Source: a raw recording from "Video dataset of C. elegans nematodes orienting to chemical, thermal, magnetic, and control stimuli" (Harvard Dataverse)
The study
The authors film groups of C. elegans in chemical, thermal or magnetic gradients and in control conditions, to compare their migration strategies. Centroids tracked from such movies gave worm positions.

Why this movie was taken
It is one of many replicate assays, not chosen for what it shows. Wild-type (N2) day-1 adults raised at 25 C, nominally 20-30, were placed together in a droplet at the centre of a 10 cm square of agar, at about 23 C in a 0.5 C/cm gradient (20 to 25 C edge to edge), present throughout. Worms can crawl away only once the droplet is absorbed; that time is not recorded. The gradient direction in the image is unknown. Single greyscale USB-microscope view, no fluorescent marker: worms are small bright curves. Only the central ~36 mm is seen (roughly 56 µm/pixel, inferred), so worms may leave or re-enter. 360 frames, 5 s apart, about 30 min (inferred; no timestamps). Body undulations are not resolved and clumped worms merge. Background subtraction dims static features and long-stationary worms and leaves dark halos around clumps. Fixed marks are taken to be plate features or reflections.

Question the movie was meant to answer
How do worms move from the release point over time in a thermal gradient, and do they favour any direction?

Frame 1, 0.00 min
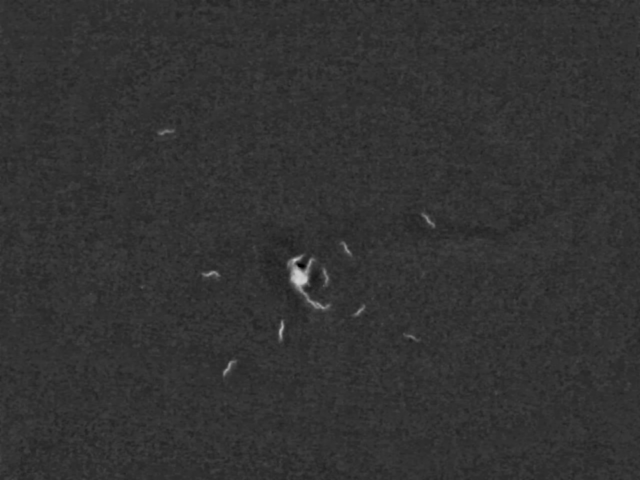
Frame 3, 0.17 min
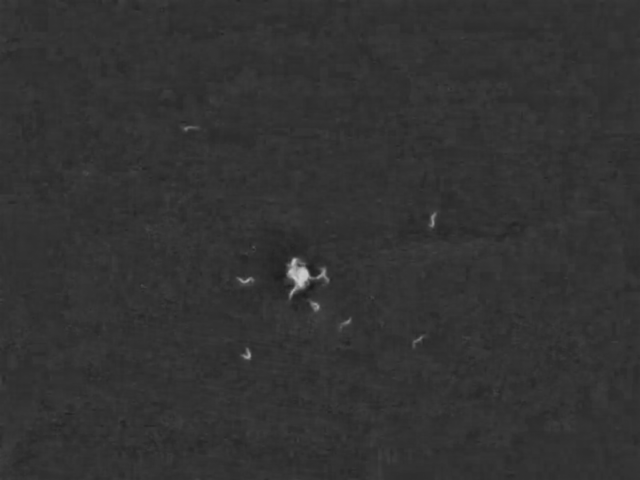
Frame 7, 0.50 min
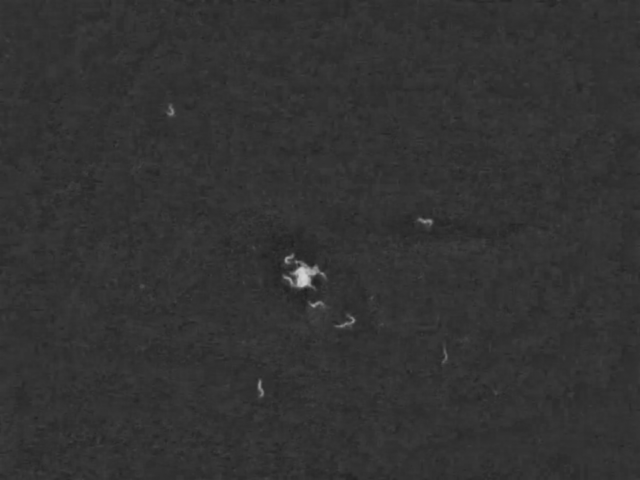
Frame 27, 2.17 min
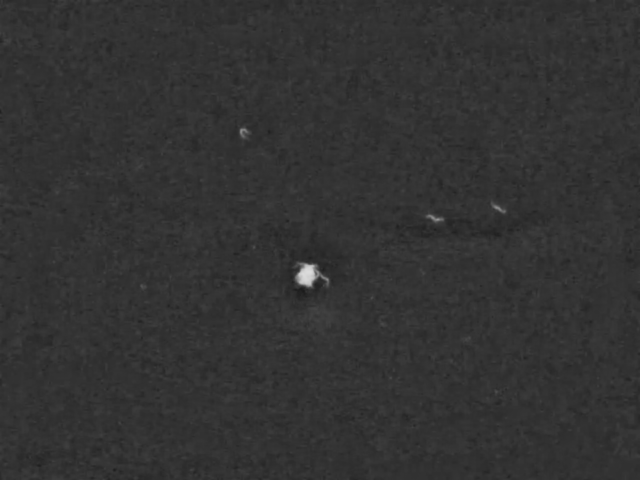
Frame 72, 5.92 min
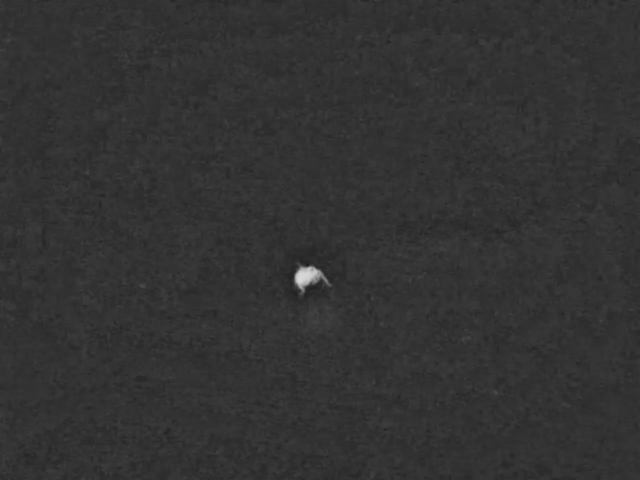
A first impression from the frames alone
Already free worms return from several sides, and none is free for over five minutes. Eight worms were loose at the start; most crawled back and merged, one left view, and none was free between about 5.4 and 10.9 min. Normal crawlers coming back to a mid-gradient point is not expected of warm-seeking, and N2 is usually a weak aggregator. Local search alone gives returns, but not retention on contact. Residual food, pheromone, touch or a water film could hold them; none is visible.

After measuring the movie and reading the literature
Loose worms rejoin the release clump, then disperse
In one movie, seven of eight worms that were already loose at the first frame crawled back into the clump at the release point within about five minutes, and no worm was seen loose in view for the next five and a half minutes; why they came back and stayed was not tested.

What was not tested comes first. Nothing here identifies the cause: no washed-worm, blank-spot or mutant test can be run on these movies. The test that could be run, blind search with a sticky centre, came out against the simplest ordinary explanation, though not decisively.

Seen: eight worms were separate from the clump in frame 1. Seven of the eight merged with it between about frames 3 and 65, from several sides; the eighth crawled off the right edge and probably lingered just outside. From frame 65 to 131 nothing loose is detectable in view, with a threshold that does detect dim edge worms. The next departure is at frame 132, 10.9 minutes. The first reader's 'none free' should read 'none free in view'.

Retention looks ordinary for this assay. The clump contracts to a compact ball, writhes for minutes, then releases worms. Two of five other movies, TTX2 and TTX9, also tighten and release late. TTX10 never empties, CTRL9 keeps loose worms, and CTRL4 could not be counted. A damp spot with film adhesion would fit, but the water is not visible, so that mechanism is inferred.

The returns are less trivial. Simulated wanderers using the worms' own steps gave two to three returns at capture radii of 28-40 px, with seven or more in at most 0.3% of runs. Observed first headings and a generous 55 px radius raise this to 3-5%. A modest simulated homing bias reproduces the count. Against homing: average heading toward the centre is near zero (0.08 +- 0.12), two worms came back by long loops, window tests in this movie are not significant (3 vs 1.5, P 0.155), and no other movie shows significant early homing. The excess rests on six far-starting worms, five of which returned, in one movie chosen because it looked striking.

My reading is start-up behaviour: local search plus a sticky, drying release spot (about 55%). Attraction to residue or other worms is a real alternative (about 28%), then chance; the thermal gradient is unlikely. The nearest paper opened, PMC6522220, already reports transient N2 clusters after transfer in a drop, followed by dispersal; PMC4358340 describes early local search. What remains new is the count of loose worms rejoining, in one movie. The source preprint could not be opened, so it may mention this. Early minutes of this movie mix start-up effects with navigation; whether that matters for the whole dataset was not measured.

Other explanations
1) Attraction to the spot (carried-over food, CO2, pheromone or other worms), about 28%. For: the simulation excess; a homing bias of k=0.2-0.3 gives 5.7-6.9 hits, P7 0.27-0.69, against 0.002 with none. Against: mean cosine of heading to centre over five early tracks 0.08 +- 0.12; 60-s rotated windows 3 returns vs 1.5 expected, P 0.155; early windows elsewhere TTX2 2 vs 0.9, TTX9 0 vs 0.0, TTX10 3 vs 3.8, CTRL9 0 vs 0.8. Few windows, so absence of homing is not shown either.

2) Chance re-encounter in local search with no special holding or attraction beyond contact, about 13%. For: two worms (E, H) hit after long loops, 308 and 1131 px of path with straight-to-centre ratios 0.12 and 0.08. Against: simulated P above.

3) Thermotaxis, under 3%: returns come from several sides of a linear gradient.

4) Artefact or reversed movie, under 2%: no duplicated frames, low-threshold check passed, crawling trails build up forward in time (movie sheets).

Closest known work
PMC6522220 (opened, passages), the nearest: N2 worms transferred in a liquid drop form initial transient clusters, then move radially outward; analysis started once the liquid had dried and worms had crawled out; liquid-film adhesion is cited (Gart et al. 2011, not opened). Same: transient N2 clustering at a drop, then dispersal. Differs: on food and no thermal gradient. Left as new: only the count of already loose worms rejoining (7 of 8, one movie), not found in the passages read.

PMC4358340 (opened, passages): about 15 min local search near the start, then global search. Same: early looping. Differs: single animals, no recapture by a group.

PMC5898907 (opened for droplet details, no match).

PMC12310198 (abstract listing only); PMC7202895 and PMC12665682 (listing only): search and collective behaviour.

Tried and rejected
Duplicate frames: none. Missed faint worms in the empty interval: none at low threshold with edge-worm positive control.

General homing by rotated 60-s windows: early, none significant in any movie; TTX10 late 12 vs 7.1, P 0.033, is the only nominal hit of 15 tests.

Mean heading to centre: TTX5 early 0.08, mid -0.31, late -0.14; TTX2 -0.01, -0.08, 0.08; TTX9 0.38 (2 tracks), 0.05, -0.06; TTX10 0.01, 0.21, 0.07; CTRL9 -0.14, -0.17, 0.01. Mixed, and later tracks often start at the clump, which biases the value outward.

Rotation of whole hand-linked tracks: 2.2 expected, P 0.0001, discarded because tracks stop at capture, which biases the null low.

Simulation limits: few early blocks (122-155, overlapping), random turn direction, independent worms, steps partly from the returning worms themselves; steps from CTRL9 give similar answers.

CTRL4 counts discarded (grid lines).

